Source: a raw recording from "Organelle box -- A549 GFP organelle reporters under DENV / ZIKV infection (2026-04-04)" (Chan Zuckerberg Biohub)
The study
Live A549 human lung adenocarcinoma cells, each well carrying one GFP-tagged organelle marker, were imaged in 3D every 6 hours on a spinning-disk confocal, either uninfected or infected with Dengue or Zika virus, usually one well per condition.

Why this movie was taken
It is one of nine fields of the Zika-infected well (D6) of the PEX3 line; the uninfected well (D4) and Dengue well (D5) are its comparisons. The collection records organelles and cell shape over time under each condition; this field was not chosen for any event. Left: GFP-PEX3, a peroxisome marker, as a maximum projection that may not span the whole cell depth, reduced in size, gamma 0.7, fixed contrast; the brightest parts can saturate. Right: label-free phase reconstructed from brightfield, one plane. Five frames, at 0, 6, 12, 18 and 24 h after the first; filming began a few hours after virus was added, exact delay and dose not given. 0.352 µm per pixel. No channel shows which cells are infected. Cells can move, divide or detach unseen between frames; bleaching, drift and focus are uncorrected. Fields of one well may overlap and are not independent replicates.

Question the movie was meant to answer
Do the amount, brightness or arrangement of the PEX3 signal, and the number and appearance of the cells, change over 24 h in the Zika-infected well, and does any change differ from the uninfected and Dengue wells?

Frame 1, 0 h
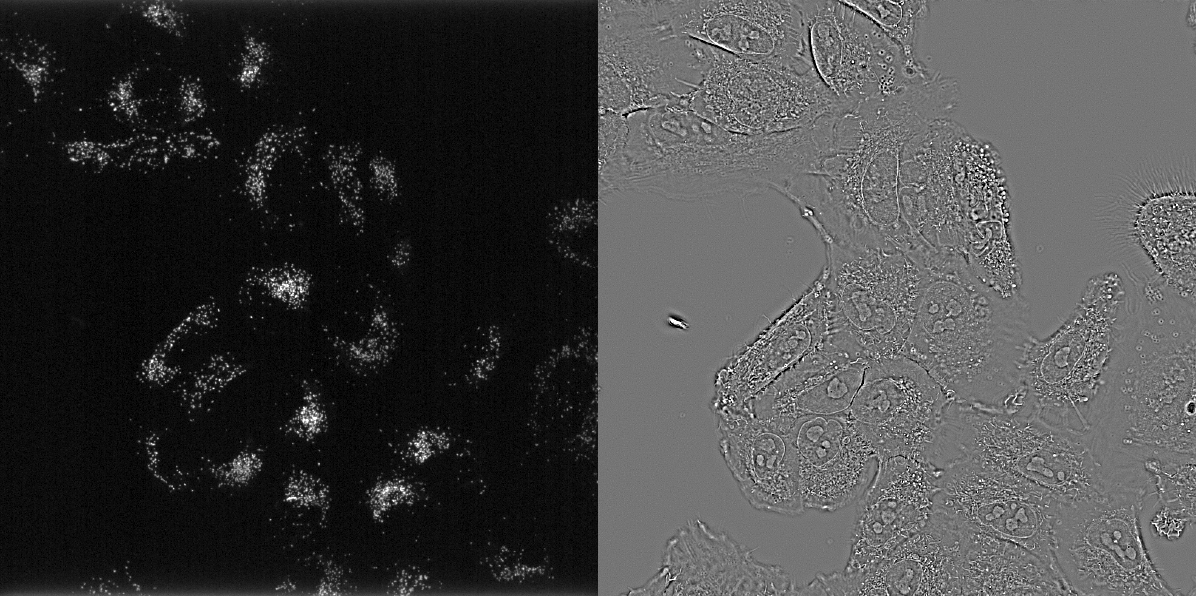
These A549 lung epithelial cells carry GFP on PEX3, a peroxisomal membrane protein that docks PEX19 as it delivers newly made membrane proteins. Peroxisomes oxidise very-long-chain fatty acids, make ether-lipid precursors, break down peroxide and carry some of the antiviral adaptor MAVS. In other work, flavivirus capsid proteins bind PEX19 and infected cells lose peroxisomes, which may blunt interferon induction. Zika also rebuilds the ER, where peroxisomes draw lipids and some membrane proteins. The movie therefore asks whether peroxisome number, brightness or placement shifts as infection proceeds.

At this first time point, a few hours after virus was added, the peroxisomes look intact: PEX3 sits in many separate puncta with little diffuse signal. Most gather beside the nucleus as a dense patch or a crescent curving around it, with few in the thin outer cytoplasm, probably because microtubule motors hold them near the cell centre. Patches differ in density and brightness between neighbours, so cells start unequal, perhaps partly through transgene expression.

Most cells are flat and spread in a loose island, with clear nuclei and prominent nucleoli. One isolated cell is compact and fringed with fine fibres, suggesting retraction or incomplete spreading, while another bears coarse vesicles along its edge. Neither identifies infection.

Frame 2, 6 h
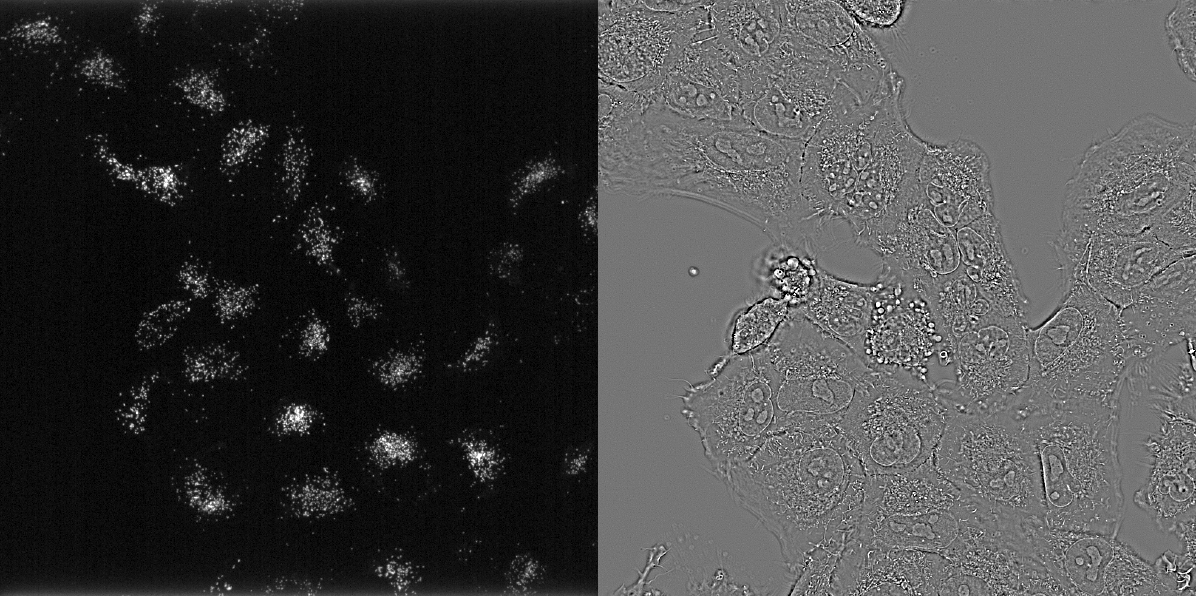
Peroxisomes persist through this interval with no field-wide loss: PEX3 still marks separate puncta gathered near the nuclei, with little diffuse signal and a similar spread of bright and dim cells. Several long crescents have given way to rounder, more compact clusters, which probably reflects cells moving and changing shape as much as any altered motor transport. Any virus-driven turnover has not visibly depleted them yet.

The cells have rearranged considerably. The island now meets flat, spread cells on the side where the fringed cell stood, though six-hour gaps prevent tracing that cell. At the island's inner notch, one cell has become small and oval and its neighbour rounded and bleb-covered, suggesting stress or early death. Nearby, another cell is beaded along its margin with coarse vesicles or blebs, while its PEX3 cluster stays compact at its centre. PEX3 puncta remain at all three positions, outlining the oval cell's rim. Zika can cause vacuolation and death in other work, but ordinary culture stress could explain these few cells.

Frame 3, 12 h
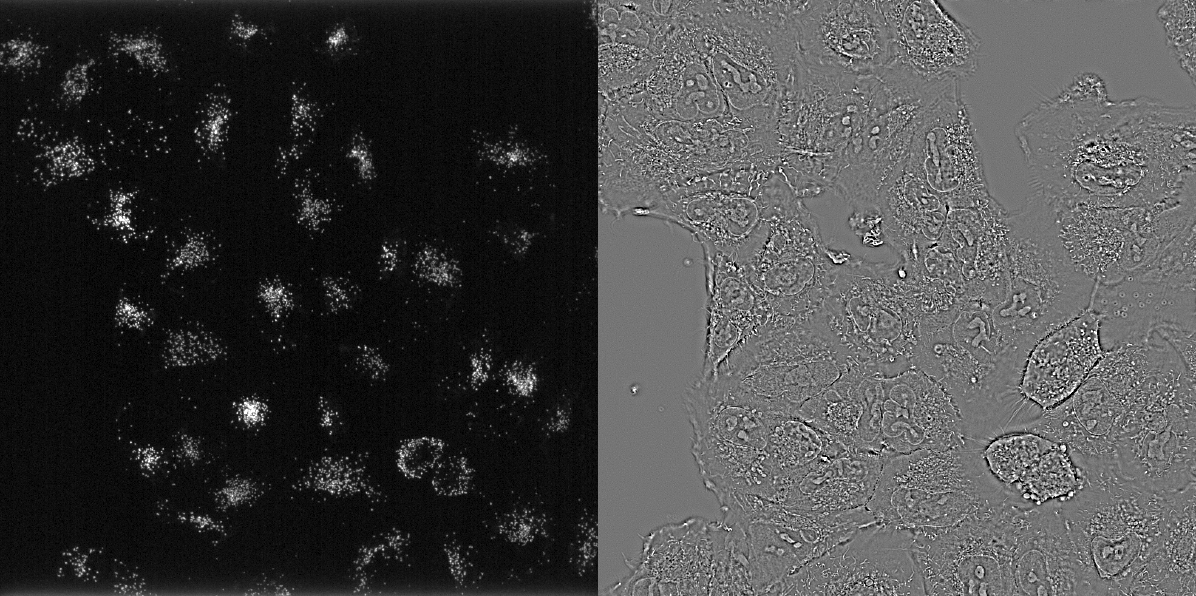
The peroxisome population of the field grows with the epithelium: countable PEX3 puncta rise by about a quarter from 6 to 12 h as cells cover more of the surface, while typical punctum brightness barely changes. Per area of cell the count stays close to its starting value, so 12 hours of filming in the Zika-infected well brings no field-wide PEX3 loss. PEX3 remains in separate puncta beside nuclei, with dim and bright cells side by side. In one cell of the upper island, puncta also scatter well into the outer cytoplasm, but one cell is not a trend.

The epithelial sheet is closing up: cells now fill much of the notch, and the island joins its neighbours across part of the former gap, probably by migration and perhaps division. The blebbing and oval cells are no longer recognisable. Small fragments without clear PEX3 signal lie in a remaining gap, probably death debris. The cell with the vesicle-beaded margin is also unrecognisable, so its fate is unknown.

Two other cells have become compact and granular, one trailing retraction fibres. In the other, PEX3 puncta form a ring beside a second patch, perhaps around a nucleus or in two touching daughters. Division or stress could explain this; neither demonstrates infection.

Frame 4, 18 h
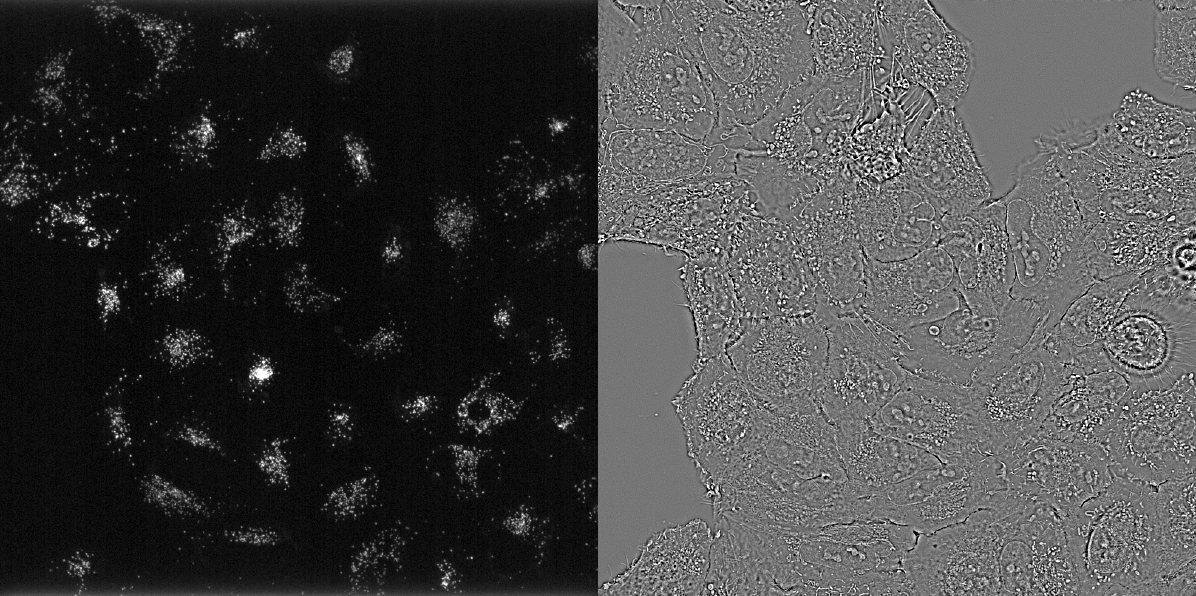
Peroxisomes still persist without field-wide loss of PEX3 at 18 h: separate puncta remain beside most nuclei, in both dim and bright cells. Their placement is loosening in some cells, with puncta scattered through the outer cytoplasm in the upper island and among cells on the opposite side. Spreading, weaker inward transport or infection could each do this. In one granular, scattered cell beside the cell-free gap, PEX3 closes into a bright ring about 3 µm across, too small to encircle a nucleus. Peroxisomes may be crowding around a vacuole or lipid droplet there. One mid-island cluster has become tighter and brighter, probably by crowding, since saturation and projection hide any change in amount.

The epithelium has closed the debris-containing gap. Neither compact, granular cell from 12 h is recognisable, and flat cells occupy that area, so they may have respread, divided or left. A crumpled cell with taut fibres now lies in the upper island, probably retracting or dying. Elsewhere a large cell has rounded up with few PEX3 puncta over it, and a smaller rounded body carries hazy signal. Mitosis or death could explain the rounding. Many cells also look more granular, possibly from lipid droplets or vesicles, though focus contributes.

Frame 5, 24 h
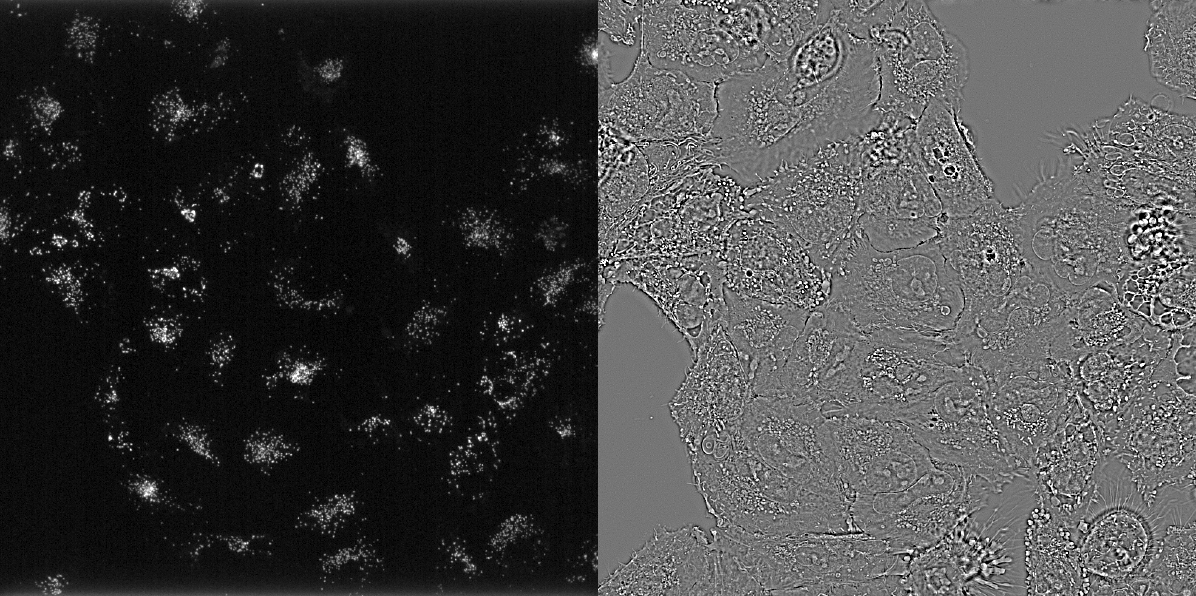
Peroxisomes are regrouping in a subset of cells rather than disappearing. In the part of the island next to the cell-free gap, PEX3 puncta now form several tight clumps and small rings, the clearest about 3.5 by 5 µm, too small to encircle a nucleus. More cells now carry such groupings than at 18 h, when one ring was clear. The rings lie in or near cells that have become coarsely granular and vesicle-filled, so peroxisomes may be crowding around vacuoles or being pushed aside by swollen or remodelled ER. Zika causes ER-derived vacuoles in other work (PMC6971992), but stress could too. Elsewhere, ordinary clusters persist and PEX3 shows no field-wide collapse, its total falling only about 5% from 18 h; the tight mid-island cluster has loosened, favouring reversible crowding.

More cells look vacuolated or distressed. Large vesicles pack the area near the former small rounded body, and a crumpled, blebbing cell has appeared at the edge of the field. The earlier rounded and crumpled cells are no longer recognisable; other compact cells, ringed by fine fibres, could be dividing, respreading or dying. Two uninfected fields at this time show neither such isolated rings nor comparable coarse granularity, which fits an effect of infection but cannot prove one from single wells.

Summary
These A549 cells keep their peroxisomes, marked by PEX3, mostly near the nucleus, where microtubule transport probably holds them. In other work, Zika infection depletes peroxisomes by 48 h in astrocytes and U251 cells (PMC6678468). Zika capsid alone does so in A549 cells, even when mutated so that it cannot bind PEX19 (PMC8874546), so the mechanism is unsettled. This movie shows no such field-wide depletion. From 0 to 12 h, PEX3 stays in separate puncta, early crescents give way to rounder clusters, and puncta number rises as cells spread, migrate or divide. Covered area grows from about 71 to 87%. The epithelium fills its notch, joins neighbouring cells, and by 18 h has closed the debris-containing gap.

At 18 h, puncta spread outward in some cells and one 3 µm ring is clear. By 24 h, several tight clumps and rings occur in or near coarsely granular, vesicle-filled cells, while ordinary clusters persist elsewhere. A few blebbing, crumpled or compact cells appear throughout, from 6 h in the case of blebbing, but more look vacuolated by 24 h. Peroxisomes therefore rearrange in a subset of cells as cell condition worsens locally, with infection one possible cause.

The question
PEX3 amount: total signal rises to 12 h, then slips by roughly 13–16% by 24 h. Per area of cell it ends about 7% below its start. It also ends lower, by about 15%, in a second Zika field, but 4–9% higher in two Dengue fields and 10–30% higher in two uninfected fields. Changing density, projection, drift and saturation could produce differences this small. Punctum brightness is steady.

Arrangement: small isolated rings appear at 24 h in both Zika fields and were not seen in the two uninfected or two Dengue fields, though one Dengue field had a few bright clumps. Puncta scattered through whole cells also occur in uninfected and Dengue fields, so scattering is not specific.

Cells: covered area rises to about 89%, and expansion occurs in every well. Coarse granularity grows from about 4 to 20–23% of cell area in the Zika fields, from 5–7 to 12–14% in Dengue, and stays at 6–8% in uninfected fields at both ends of filming; focus may contribute. Large vacuoles also occur in a Dengue field, while compact and blebbing cells occur without infection. The contrasts point to a Zika-associated change by 24 h, but with two fields from one well each, and no marker of infected cells, they are suggestive only.

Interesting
1. PEX3 rings a few micrometres wide (18 and 24 h), repeated in a second Zika field. Peroxisomes may crowd around vacuoles or lipid droplets, or some PEX3 may coat another membrane. I am confident the rings exist, unsure of their cause. Test with high-resolution 3D imaging of PEX3, a matrix peroxisome marker, lipid droplet and lysosome dyes, and viral envelope or dsRNA staining.

2. Hazy signal over the small rounded body at 18 h and the vesicle-packed area near it at 24 h. PEX3 may be mislocalised or released in dying cells, but out-of-focus puncta or autofluorescence are equally likely, and a flat uninfected cell also shows diffuse signal. Confidence is low. Test with full z-stacks, untagged cells and a death dye.

3. Compact cells disappear while the sheet stays closed or closes (12–24 h). Neighbours may cover sites of cell loss, or the cells may divide or respread. Closure is clear, their fate is not. Test with imaging every few minutes, DNA and caspase reporters, in infected and uninfected wells.

